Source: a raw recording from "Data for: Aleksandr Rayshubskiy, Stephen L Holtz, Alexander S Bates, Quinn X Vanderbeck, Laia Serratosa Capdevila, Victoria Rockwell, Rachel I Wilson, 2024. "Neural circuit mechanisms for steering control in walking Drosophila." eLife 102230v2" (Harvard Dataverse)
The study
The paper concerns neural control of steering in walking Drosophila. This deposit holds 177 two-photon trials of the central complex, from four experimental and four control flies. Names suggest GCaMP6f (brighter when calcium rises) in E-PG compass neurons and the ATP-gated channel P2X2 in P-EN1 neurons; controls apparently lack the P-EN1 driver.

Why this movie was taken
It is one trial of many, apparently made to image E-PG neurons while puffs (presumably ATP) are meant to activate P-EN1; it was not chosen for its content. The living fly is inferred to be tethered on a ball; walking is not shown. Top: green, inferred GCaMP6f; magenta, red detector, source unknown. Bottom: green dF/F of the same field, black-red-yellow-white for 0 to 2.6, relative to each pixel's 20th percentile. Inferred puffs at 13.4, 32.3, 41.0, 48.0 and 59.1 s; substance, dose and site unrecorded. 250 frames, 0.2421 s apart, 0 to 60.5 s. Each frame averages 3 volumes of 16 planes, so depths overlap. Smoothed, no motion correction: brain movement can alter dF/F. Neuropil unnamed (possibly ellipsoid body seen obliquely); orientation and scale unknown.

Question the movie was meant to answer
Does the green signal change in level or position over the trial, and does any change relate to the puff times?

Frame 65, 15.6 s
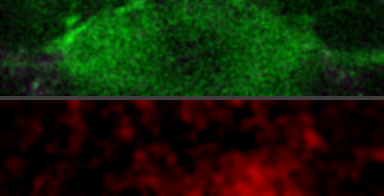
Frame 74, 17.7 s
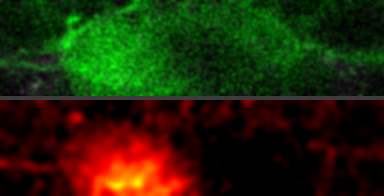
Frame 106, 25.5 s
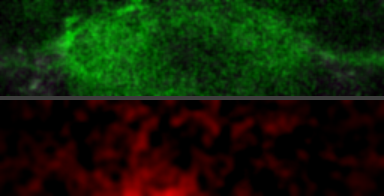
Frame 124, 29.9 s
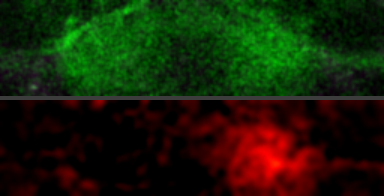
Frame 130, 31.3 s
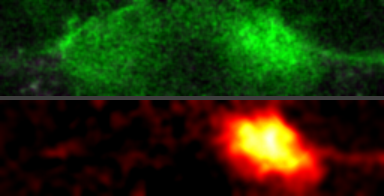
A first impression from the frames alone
Puffs drive the E-PG bump to one fixed place, whatever its starting position. Seen: after the 13.4, 32.3, 41.0, 48.0 and 59.1 s puffs, E-PG calcium rises within about 0.5 s and crests within about 1 s in the same open-edge part of this flank. The bump started from the middle of the edge (13.4, 48.0 s), deeper in the flank (32.3 s), weakly at the site (41.0 s) and near silence (59.1 s). Known: P-EN1 cells normally shift the bump relative to its current position. Inference: a puff at a fixed site excites a fixed subset of P-EN1 cells and sets an absolute position instead of adding a rotation. A fixed endpoint is expected from local stimulation; the informative part is that even a near-silent network gives the same result, so no existing bump is needed for amplification.

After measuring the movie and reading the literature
Puffs move fly compass signal to fixed spot
In this fly, all five inferred chemical puffs were followed within a second by the brain's compass signal appearing at one place, a tendency the authors already describe in their Methods.

First, what is missing. The decisive test is start against end position across many trials, with the pipette moved. The pipette could not be moved, and only fly 22 had spread-out starts, two of them far from the target. Whether an empty ring responds was not testable, because the lower ring lies outside the field.

E-PG neurons form the fly's compass: a ring with one bump of activity, which P-EN1 cells push round. After all five puffs in this movie E-PG calcium rose in one part of the right flank, with onset 0.09-0.30 s and crest 0.75-0.82 s (frames). In both trials of this fly 10 of 11 puffs did so; one failed. The maps agree beyond time-shifted puffs (r 0.78, p=0.010; trial 2 0.79, p=0.008), with shift around main-movie puffs under 2 px.

Is it a set position? Over the six fly 22 puffs with a measurable start, slope is -0.010 +- 0.024 and offset sd 98 degrees. My earlier n=5 figure had dropped a puff. With a strict cut-off only three starts remain and the slope is uninformative. The two far starts were weak and at the cut edge, so the result is good but thin.

In flies 19 and 23 responses also repeat at one site, different in each, but their starts were alike, so a constant rotation would fit equally. Fly 19's fourth response was weak and mixed, fly 23's target is partly out of view, and its brain shifted up to 4.1 px. One control showed no locking over seven puffs (p=0.92), though one puff was followed by a large bump; sham times in a no-puff trial gave nothing (p=0.52).

Each frame averages three volumes and 16 planes. This can hide a fast sweep between old and new sites, so 'jump' is not shown, and it blurs position. It would not lock a rise to puffs. The cut field and clipping make the 4.6 degree endpoint scatter too small.

The idea is already in print: the authors state that the bump tended to jump to the same location and that they timed puffs to exploit it. Which P-EN1 cells fire, and why the old bump fades, is inferred.

On silence, four of five puffs with little visible bump gave 1.48-1.93 dF/F. Two began in that trial's quietest frames; two others had residual signal near the target. P-EN activation had already been tested for effects on E-PG cells in dissected brains. This remains a lead.

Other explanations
(1) Coincidence with spontaneous movement: under 2% for fly 22 (p=0.004-0.010 in both trials; control and sham null). A single puff can coincide: control 46.0 s. (2) Constant rotation added to the current position: about 5% in fly 22 (offset sd 98 deg); not excluded in flies 19 and 23. (3) Movement, pressure or pipette artefact: about 2% in fly 22 (shift at most 1.7 px); fly 23 shifted up to 4.1 px in x, so its map is less safe. (4) Hand timing of puffs, stated in the Methods: makes starts non-random; does not set the endpoint. (5) 'Silence' is a bump outside the field or in the baseline: about 50%. Against it: with a 5th-percentile baseline, the 27.0 and 58.1 s pre-puff frames of trial 2 are among the quietest 5% of that trial. For it: the 59.1 and 48.6 s starts are only at the 29th and 38th percentile, with residual signal near the target, and the lower ring is unseen.

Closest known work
PMC12279373 (opened at passages) is nearest: same data, states the same-location jump; left as new are a start-versus-end measurement and puffs with little visible bump. PMC5440168 (opened at passages): P-EN activation while imaging E-PG in dissected brains, described as a functional connectivity test; light, not a local puff, no endpoint. Green et al. 2019: cited by the source for the method and the jump; the id tried was not in the collection, so not opened. PMC10881397 (opened at passages): P2X2 and bridge ATP in PFL2 cells. PMC10881393 (opened at passages): no P2X2 found.

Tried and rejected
My first regression left out the 48.0 s puff and was quoted with n=5; corrected above. 98th-percentile peak as the response: in fly 23 the old bump dominates it, so change maps were used. Left-flank raw signal for a hidden resting bump: 0.350 before the 59.1 s puff, 0.343 during a strong right bump, 0.452 with a left bump, so none clear. The control's favourite bottom-right site is not puff-locked. Not possible here: moving the pipette, all 177 trials, all control flies, the unseen lower ring, single planes. Searches found no other paper on P-EN endpoint.

